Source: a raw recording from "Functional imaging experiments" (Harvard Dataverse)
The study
Two-photon imaging of one mushroom body output neuron type (MBON03, MBON04 or MBON22) in each of 27 tethered Drosophila, in five 5-min trials: alone, before, during, and 1 h and 2 h after a second fly entered.

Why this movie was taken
The collection allows neural activity to be compared across social epochs and housing; the alone trial is each fly's control. This is epoch 5: the second fly entered 2 h earlier and is still present. The head-fixed adult female on an air-supported ball was single-housed (inferred from "iso"). MBON03 (MBON-beta'2mp) neurites express GCaMP6s and tdTomato. Three panels show one plane: top, green GCaMP6s (calcium); middle, GCaMP6s dF/F, black (0 or less) to pale yellow (3.5 or more), F0 being each pixel's 20th percentile in this movie; bottom, magenta tdTomato (calcium-insensitive). 300 frames, 1.00 s apart, 0 to 300.6 s from scan start, each averaging 8 raw frames; 0.311 µm/pixel, orientation unknown. No timed stimulus; walking and encounters are not shown. Aligned on tdTomato and smoothed; edges filled by reflection. Focal drift, deformation and bleaching are uncorrected, so changes shared with tdTomato may not be calcium. Brightness is not comparable between movies. The authors excluded the first minute because of possible scan-onset effects.

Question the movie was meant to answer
Does GCaMP6s signal in MBON03 neurites vary over this trial, when and where, and does tdTomato vary with it?

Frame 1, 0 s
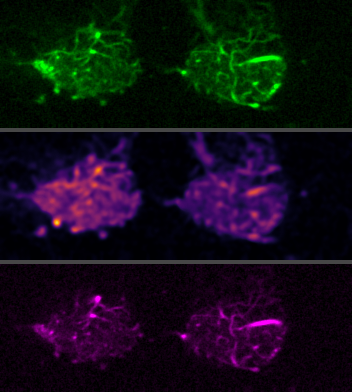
MBON03 is a mushroom body output neuron, filmed here as two dense arbors that probably lie on either side of the midline, one per hemisphere. Fine, beaded branches fill each territory, and thicker neurites, bright with tdTomato too, run through one of them. In other work, its dendrites in the β'2mp compartment collect input from Kenyon cells, whose synapses local dopamine neurons can strengthen or weaken. MBON03 itself is glutamatergic, and its output helps bias approach and avoidance. Calcium enters as the neuron is excited, so GCaMP6s reports its drive, slowly, over about a second or more. This trial asks how that activity varies in a previously isolated female after two hours with another fly.

At scan start, calcium appears above its low baseline throughout both arbors, more strongly in the one whose dF/F is broadly brighter, with small hotspots at its margin and along a branch. The spread across whole arbors fits a shared rise in drive more than isolated local input, but tdTomato has no dF/F panel, and one frame cannot exclude focus or bleaching. Scan onset, perhaps through laser light or sound, could also have excited the neuron, so this is not yet evidence of a social response.

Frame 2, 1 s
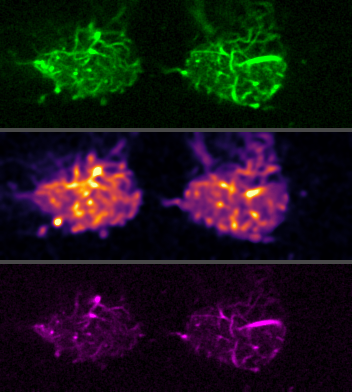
MBON03 is becoming more active in both hemispheres at once: within a second, calcium climbs throughout both arbors, and dF/F reaches the top of its scale at a few branch points and thicker neurites. tdTomato shows no matching overall brightening, so most of this rise is probably calcium. A small focus shift does contribute locally, because a cluster at the outer tip of the left arbor dims in both GCaMP6s and tdTomato.

The simultaneous rise suggests input shared by the two hemispheres, perhaps broad Kenyon-cell drive or an arousal or movement signal, since separate local inputs would not be expected to rise together. The thick process above the right arbor barely changes, so the increase is mainly in the arbors. The hotspots along thicker branches may reflect summed drive or spikes, though focus could exaggerate them. The rise begins with the scan, so a scan-onset response remains as plausible as a social one.

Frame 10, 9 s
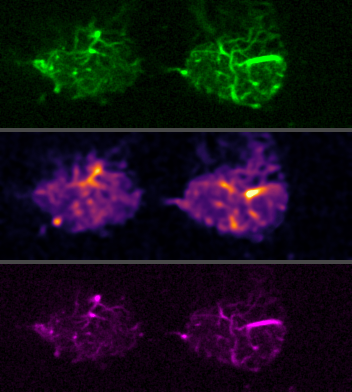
MBON03's activity now subsides in both hemispheres, with the right lagging the left by only about a second. Calcium is near its maximum in the left arbor from 1 to 3 s and in the right at 3 to 4 s. By 5 s the left fine branches have lost about a quarter of their peak dF/F and the right about a tenth, yet by 9 s both stand at roughly half of peak. tdTomato falls far less, by about 15%, so most of this decline is probably calcium clearing as drive wanes, slowed by GCaMP6s's own decay over seconds.

The small lag only slightly qualifies my earlier emphasis on simultaneous input: a common drive probably starts the response, and each hemisphere's Kenyon-cell input, inhibition or excitability may shift its peak a little.

The thick neurites stay high in dF/F. Calcium could linger there, but a focal offset from their baseline could do the same. At 6 s a brief focus shift changes which branches appear in tdTomato too, so that moment's redistribution is not activity. The timing still fits a scan-onset transient.

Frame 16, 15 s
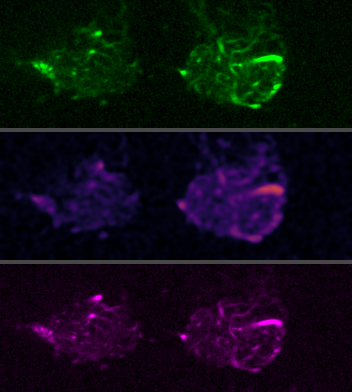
MBON03 loses most of its remaining drive here, and the left hemisphere quiets further than the right. Calcium stays roughly level in both arbors until about 11 s, then falls through their fine branches. By 15 s the left arbor is close to its low baseline, while the right keeps a modest, widespread elevation. The pause before the fall suggests that input continued for a few seconds before weakening, rather than calcium simply decaying from the first peak. tdTomato remains visible across the fine arbors without a matching loss, so the broad decline is probably calcium being cleared. Stronger residual excitation or slower clearance could explain the right arbor's lag.

The thick-branch hotspots are less trustworthy: the connecting branch in the left arbor and the inner end of the right arbor's thick neurite fade in tdTomato too, while the left outer-tip cluster sharpens in both channels. This favours focus over the lingering calcium I suggested at 9 s. The subsiding response still fits a scan-onset transient.

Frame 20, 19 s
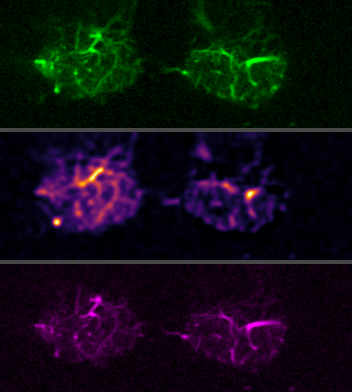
MBON03 first finishes quieting in both hemispheres, then is re-excited mainly in the left. By 17 s calcium is near baseline across the left arbor, and the right has lost most of its lingering elevation. Within the next second the left arbor's fine branches brighten broadly, with GCaMP6s rising by about 60% relative to tdTomato, so fresh calcium entry is likely; it climbs further by 19 s. The right arbor shares this rise only weakly, gaining under 20% by the same measure. A common input could therefore reach both neurons, with Kenyon-cell drive, inhibition or excitability making it much stronger on the left.

The strongest hotspots are less secure. By 19 s tdTomato also reveals the left arbor's forked branch, the bend of the right thick neurite and a process extending toward the midline, so a focal shift exaggerates their dF/F and could mask some activity on the right. A rise this late is hard to explain as the initial scan-onset response alone, but nothing here ties it to the other fly.

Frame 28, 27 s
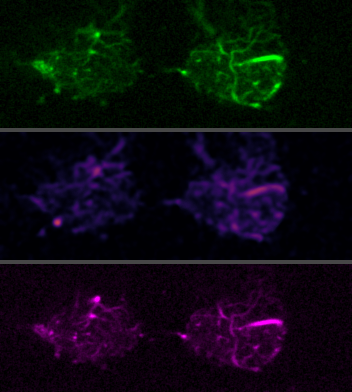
MBON03's second activation proves brief: the left arbor loses most of its extra calcium between 19 and 22 s, then settles to a low level by 24 s. Its fine branches dim broadly in GCaMP6s while tdTomato persists across them, so the fall is probably mostly calcium being cleared after a short burst of input, at a pace GCaMP6s decay could explain. The left fork's hotspot is less secure, since its connecting branch fades in tdTomato too.

The right arbor does not fall with the left. The weak elevation it gained at 18 s stays nearly level relative to tdTomato through 27 s, and becomes visible across its fine branches by 22 s as the plane shifts back. Modest continuing drive could explain this, while the brighter lower rim and central branch emerge in tdTomato as well, so those parts are focal. The two neurons thus differ in time course as well as strength: a short burst on the left, a faint and longer elevation on the right. The brief return of the left fork and lower spot at 26 s, along with the midline process, looks focal rather than a new burst.

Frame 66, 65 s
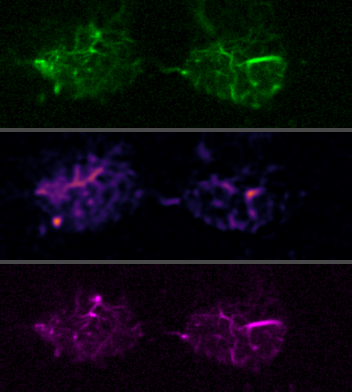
MBON03 keeps receiving brief inputs in this interval, mainly in the left hemisphere, with quiet gaps between. The clearest comes at 34 to 35 s: calcium rises from near baseline at 32 s throughout the left arbor's fine branches and fades over the next four seconds, a pace GCaMP6s decay could explain. At 35 s tdTomato closely matches 41 and 52 s, when GCaMP6s relative to tdTomato was about a third lower, so calcium entry is likely. The right arbor joins weakly, about a fifth above its matching moments.

Smaller left-sided rises follow at about 44, 51, 59 and 65 s. At 60 s, back in the usual plane, the left arbor is still about 1.3 times brighter than at 46 or 52 s.

Focus complicates the onsets. At 33, 44, 59 and 65 s the left connecting branch, left lower spot, midline process and bend of the right thick neurite light up together, and tdTomato shows the same neurites, so those hotspots are a recurring focal shift, perhaps from brain movement. The calcium that remains once the plane returns is not explained by that shift. The 19 s burst began in the same way, so movement and drive to MBON03 may go together.

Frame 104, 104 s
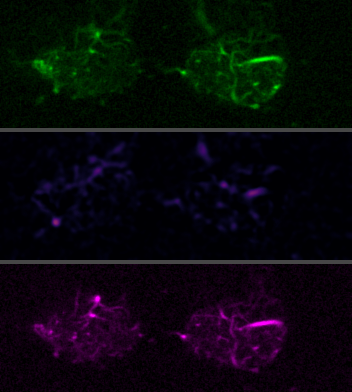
MBON03 is mostly quiet here but receives one modest left-sided input near 90 s. Calcium is close to baseline in the left arbor from 85 to 89 s. At 90 s the plane shifts and the arbor brightens; by 92 s the plane has returned, yet calcium stays raised throughout its fine branches. It is renewed slightly around 95 s and fades by 100 s. At 95 s GCaMP6s relative to tdTomato is about 1.3 to 1.5 times that at 79, 86 and 87 s in nearly the same plane, so calcium entry is likely. The right arbor changes little.

The earlier peaks are less secure. At 71 and 78 s both arbors carry only weak dF/F. At 84 s the left curved branch and the bend of the right thick neurite become prominent in tdTomato as well as GCaMP6s, so those hotspots are mainly different neurites entering focus, and little calcium is left on the left when the plane returns at 85 s.

Movement can thus come without a burst, at 84 s, or at the start of one, at 90 s. By 104 s both arbors are nearly quiet. Nothing past the first minute here approaches the scan-start response.

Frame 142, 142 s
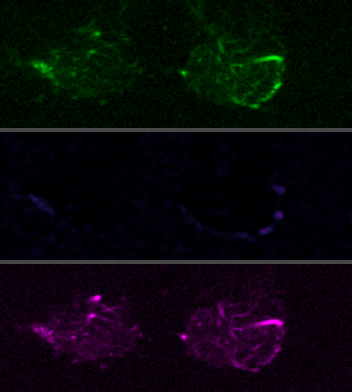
MBON03 stays weakly driven here and drifts toward its quietest state so far, without a convincing new burst in either hemisphere. The left outer-tip cluster and the right arbor's beaded lower rim stand out in dF/F at 110, 117, 123, 136 and 142 s, but tdTomato shows the same structures sharpening. At 129 s, when the brain returns closer to the 104 s plane, the rim signal disappears, so these neurites are probably entering focus rather than becoming selectively active.

Within the rim-containing plane, a faint elevation across the fine branches at 110 s has mostly gone by 123 s, and after a slight rebound at 136 s little remains at 142 s. tdTomato changes less, so a small amount of calcium may be clearing as residual input wanes, though finer focal drift or GCaMP6s bleaching could contribute. Continued low activity with the second fly still present gives no sign of sustained strong drive to MBON03 from its company alone; brief encounters would be invisible here.

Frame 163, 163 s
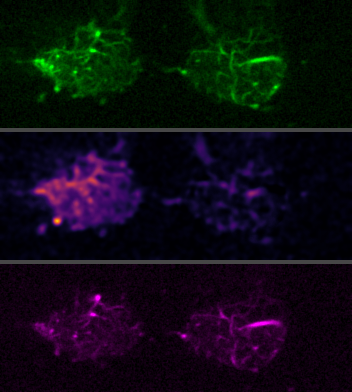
MBON03 is driven again, and this time the left arbor's response is hard to explain by focus. Both hemispheres are near baseline at 145 s. By 149 s calcium has risen throughout the left arbor's fine branches while tdTomato keeps almost the same form there, and it climbs further by 152 s. By 163 s it is much higher across that arbor, with tdTomato little brighter, so fresh calcium entry is likely. The right arbor shows only weak, branch-shaped elevation, partly because its thick neurites have shifted in focus.

This favours input or excitability differing between hemispheres. Two bursts are involved: calcium peaks at about 152 s in the usual plane, a large brain shift at 153 s exposes other neurites in both channels, and back near the earlier plane at 156 s the left arbor is nearly quiet before it rises again from about 160 s. The first rise begins with a smaller focal shift at 147 s, and the second follows further shifts at 158 and 162 s, so drive may accompany movement; a social trigger remains untested.

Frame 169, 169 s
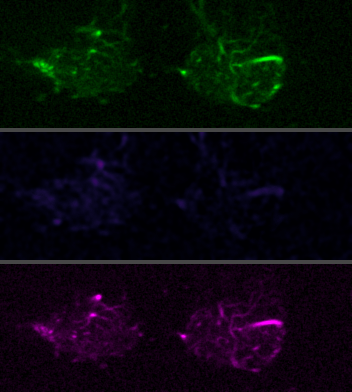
MBON03's burst is briefer than it looked and reaches the right hemisphere after the left. The left arbor is already losing calcium by 164 s, while the right gains it through its fine branches and some thicker neurites, reaching its highest level at about 165 s. tdTomato keeps nearly the same form in the right arbor between 163 and 165 s, so most of that rise is probably calcium. At 163 s I read the right side's weakness as a hemispheric difference in drive; it now looks largely like a delay.

Left leading right by a second or two also occurred at scan start, so common drive may engage the two MBON03 neurons at different times, through different inputs or excitability.

Both then fade together, at a pace GCaMP6s decay could explain once input stops, and are near baseline by 169 s. The left connecting branch fades in tdTomato too, and the right rim weakens in it at 169 s, so focus exaggerates the late fall.

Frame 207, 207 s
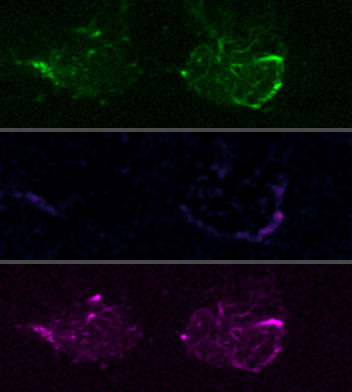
MBON03 is driven twice more in the left hemisphere, weakly and briefly, before it settles. Calcium has almost returned to baseline by 169 s, then rises again throughout the left fine branches to a peak at about 172 s. It is back in the usual plane by then, with tdTomato keeping nearly the same form, and GCaMP6s relative to tdTomato is about 1.4 times its 169 s level. This is therefore a second input rather than a remnant of the 163 s burst, and the weak calcium left at 175 s is its tail, mostly gone by 182 s. A smaller left-sided rise at 198 to 199 s fades within two or three seconds. The right arbor shows no matching broad elevation either time, which keeps unequal drive likely.

Outside these moments both arbors are close to baseline from 188 s. The left outer tip and right lower rim still stand out in dF/F at 175, 182 and 207 s, which repeats the focal signature seen from 110 to 142 s. At 207 s they reappear while the left fine branches are quiet, so selective activity there is unlikely. Bleaching may deepen this late quiet. MBON03 thus seems to be driven in short bursts separated by rest.

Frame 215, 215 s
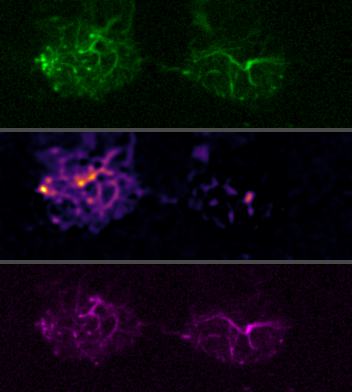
MBON03 is strongly driven again, in the left hemisphere, and here the return of the brain to its earlier plane gives the cleanest evidence for calcium so far. Both arbors are quiet at 208 s; by 210 s tissue movement shifts the plane and the left arbor brightens. At 212 s tdTomato has almost regained its 208 s form, yet GCaMP6s remains much higher throughout the left fine branches, so calcium has entered. It is already declining at 214 s in that same plane, as expected when a brief input ends.

The right arbor gains only a trace of calcium and shows no delayed rise by 214 s, unlike at 165 s. This restores the case for hemisphere-specific input, inhibition or excitability, which I had reduced largely to a delay at 169 s.

At 215 s the forked and curved left branches flare, but tdTomato shows them entering focus too, so a second burst is uncertain. Onset close to movement suggests motor- or arousal-related drive; a social trigger remains untested.

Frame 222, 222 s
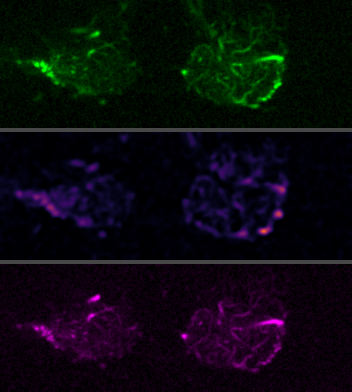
MBON03 did receive a second left-sided input around 215 to 217 s, which I called uncertain at 215 s. As the forked and curved branches leave focus, calcium at 217 s is higher throughout the left arbor's fine branches than it was at 212 s in the same plane, then falls steadily and is mostly gone by 221 s. tdTomato keeps much the same form there over that decline, so the fall is mainly calcium clearing, at a pace GCaMP6s decay could explain. The 212 s burst was already fading by 214 s, so renewed drive fits better than a remnant.

The right arbor stays nearly dark in dF/F at 217 s, when the left is high, which supports unequal drive. From 218 s a weak elevation then spreads through its fine branches and holds to 222 s. tdTomato across that arbor does not brighten to match, so this is probably a delayed and weaker right-sided response. The brightest rim hotspots at 222 s, like the left outer tip, coincide with tdTomato sharpening along the same neurites and are mainly focal.

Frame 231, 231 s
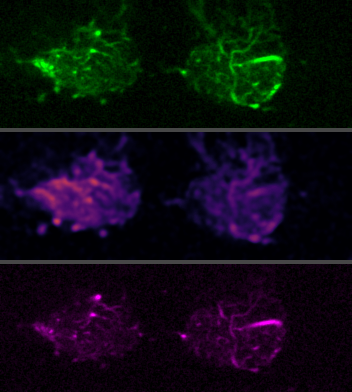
MBON03 rests briefly, then is driven again in both hemispheres, more strongly in the left. Between 223 and 228 s its fine branches go quiet. The outer-tip and rim hotspots vanish at 225 s and return at 227 s as the plane shifts, while the branches around them stay dark, so those spots are focal, as suspected.

At 229 s the brain shifts again and calcium may begin rising in the left arbor, though newly focused branches contribute. By 231 s GCaMP6s is high throughout the left arbor and moderately raised across the right. tdTomato closely matches 225 s, when both were nearly dark, so calcium entry is the best explanation on both sides.

Unlike at 212 s, the right arbor clearly takes part. Hemispheric coupling therefore seems to vary from burst to burst, perhaps because shared drive meets different local input or inhibition. A left lead is plausible, but the 229 s shift obscures it. Onset near brain movement again suggests motor or arousal drive; a social trigger remains untested.

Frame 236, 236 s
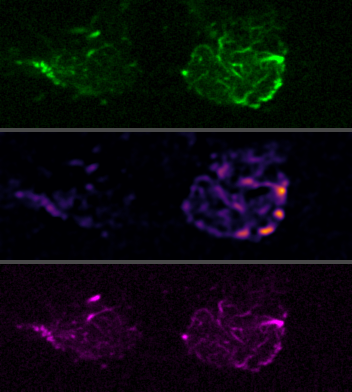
MBON03's burst ends in the left hemisphere while the right stays active: calcium falls steadily through the left fine branches from 231 s and is nearly back to baseline by 236 s. At 233 s tdTomato there closely matches 231 s while GCaMP6s is already clearly lower, and its fine-branch signal persists to 236 s. The fall is therefore mostly calcium clearing after a brief input, at a pace GCaMP6s decay could explain. The outer-tip strip and two upper spots remain, but these also stand out in tdTomato.

The right arbor peaks about a second later, at 232 s, and holds most of its gain. At 236 s GCaMP6s relative to tdTomato in its fine branches has lost only about a tenth of its peak value, while the left has lost nearly half. Continued input or slower clearance on the right could produce this; GCaMP6s decay alone should not differ between sides. The rim hotspots are a separate matter. They fade at 233 s and return by 236 s as tdTomato sharpens along the same rim and central branches, so focus sets their brightness.

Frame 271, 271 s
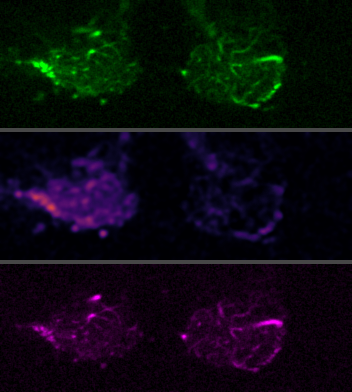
MBON03 stays active a little longer in the right hemisphere, rests in both for over twenty seconds, and is then driven again, mainly in the left. The left fine branches are at baseline by 237 s, but the right keeps a broad elevation to about 241 s and loses it by 244 s. At 240 s its tdTomato resembles 246 s, when GCaMP6s was about a quarter lower, so this is lingering calcium. Both arbors then stay quiet to 267 s, apart from right rim hotspots that come and go with tdTomato at 248 and 259 s.

A focal shift at 268 s precedes the next burst. Calcium rises through the left fine branches from 269 s and is near its maximum by 270 to 271 s, strongest in the outer-tip cluster. tdTomato there keeps much the same form and is only slightly brighter than at 259 s, so this is probably fresh calcium entry.

The right arbor gains only a weak, diffuse elevation, again favouring unequal input, inhibition or excitability, though a delayed response could still follow. Faint signal also appears along the processes above both arbors, barely visible in tdTomato, so excitation may extend beyond the dendrites.

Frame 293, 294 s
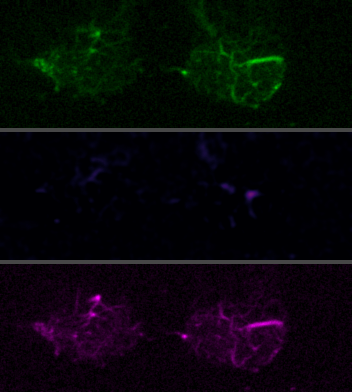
MBON03 is driven twice in this interval and then falls quiet in both hemispheres. The first input is already waning in the left arbor by 275 s, when calcium rises weakly across the right. By 278 s the left fine branches are dimmer still; the outer-tip and rim hotspots stand out, but tdTomato sharpens there too. At 283 s calcium is high again throughout the left arbor and into the process above it, and by 287 s the right arbor is also broadly raised. Its tdTomato resembles 271 s, when GCaMP6s was much lower there, so this rise is probably calcium.

Left before right, twice, suggests shared drive reaching the right later, so my 271 s emphasis on unequal drive was partly a delay. Focus changes between these moments leave the lag uncertain.

Both arbors are nearly at baseline by 290 s and quiet at 294 s, while tdTomato persists, consistent with calcium clearing once input stops. The remaining inner right spot is a branch entering focus. The cause of these bursts remains untested.

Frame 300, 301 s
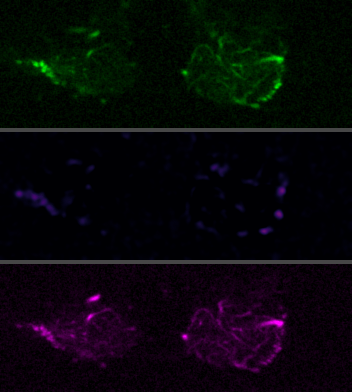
MBON03 stays at rest in both hemispheres as the trial ends, even though the brain moves twice. From 295 to 298 s the left fork, the bend of the right thick neurite and the midline process stand out in dF/F, then vanish by 299 s. At 301 s the outer-tip cluster and beaded right rim appear instead. tdTomato shows the same neurites entering focus each time, while the fine branches around them stay dark, so these are probably two opposite focal shifts without broad calcium entry. Movement therefore does not always bring drive.

Still, the link holds across the trial. After the first 20 s, 12 of 20 shifts that expose the fork were followed by clearly more left-sided GCaMP6s relative to tdTomato once the plane returned, well beyond chance. Motor or arousal-related input is thus a reasonable guess, although the fly's behaviour is not shown.

MBON03 looks mostly quiet, interrupted by brief inputs, often stronger or earlier in the left arbor. The best-supported later bursts, around 163, 212 to 217, 231, 270 and 283 s, outlast the scan-onset explanation and are not matched by tdTomato. Their cause, including any social role, remains open.

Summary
MBON03 reads out Kenyon-cell input in β'2mp. In other work, dopamine tunes those synapses, and activating this neuron together with its glutamatergic neighbours drives avoidance while blocking them favours approach (PMC4416108). Here two arbors, probably one per hemisphere, alternated between rest and bursts of seconds, with calcium rising through whole fine-branched arbors and then clearing.

Activity was already raised at 0 s, peaked at about 1 to 3 s on the left and 3 to 4 s on the right, and had largely subsided by 17 s. Scan onset could explain that response. Left-dominated bursts followed at about 18 to 19 and 34 s, with smaller ones at 44, 51, 59, 65 and 90 s. From 105 to 145 s drive was low. Bursts returned at about 152, 163, 172, 212, 217, 231, 270 and 283 s, and a faint one at 198 s. The left was usually stronger or earlier; the right joined clearly at 164 to 165, 231 and 286 s, weakly from 218 s, and stayed raised to about 241 s after the left had cleared. Both arbors were quiet from 244 to 267 s and from 294 to 301 s.

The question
Largely answered for one plane. GCaMP6s signal in MBON03 does vary, mainly through the fine branches of whole arbors. The clearest comparisons are 35 with 41 s and 208 with 212 s (left), 163 with 165 s (right), and 225 with 231 s (both): GCaMP6s differs while tdTomato stays similar, so calcium entry is likely.

tdTomato also varies. It loses roughly a quarter to a third over the trial, as bleaching would do, rises slightly in the strongest bursts, and chiefly changes in which neurites are in focus. At 301 s the outer tip and beaded rim stand out in both channels while the fine arbors are dark in dF/F, so those spots are focal. Small changes and exact lags remain uncertain. This movie cannot show a social cause.

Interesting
The left arbor often leads or dominates, and the right's participation varies. Shared drive may meet different local input, inhibition or excitability in each hemisphere. I am fairly confident of the inequality at 163, 212, 217 and 270 s, less of the lags. Fast volumetric imaging of both arbors, repeated across flies, would test it.

Left-sided bursts tend to begin with a brief brain shift: 12 of 20 such shifts after 20 s were followed by more left GCaMP6s relative to tdTomato, well above a time-shifted comparison. Shifts at 84 and 295 s were not. Self-motion or arousal is a plausible guess. Synchronized video and ball tracking would test it.

The bursts do not require a companion. In the same fly's alone trial, whole-arbor rises also appear, on the left near 131 s and in both arbors near 174 s, and GCaMP6s also starts raised there and in the 1 h trial. Whether company changes their size or rate needs all flies.

Calcium rises across whole arbors, and at 271 and 283 s probably into the process above the left one. This could mean broad Kenyon-cell input or spikes spreading through the neuron. I am moderately confident of the spread, but not of its mechanism. Voltage imaging or patch recording, with Kenyon-cell silencing, would distinguish them.

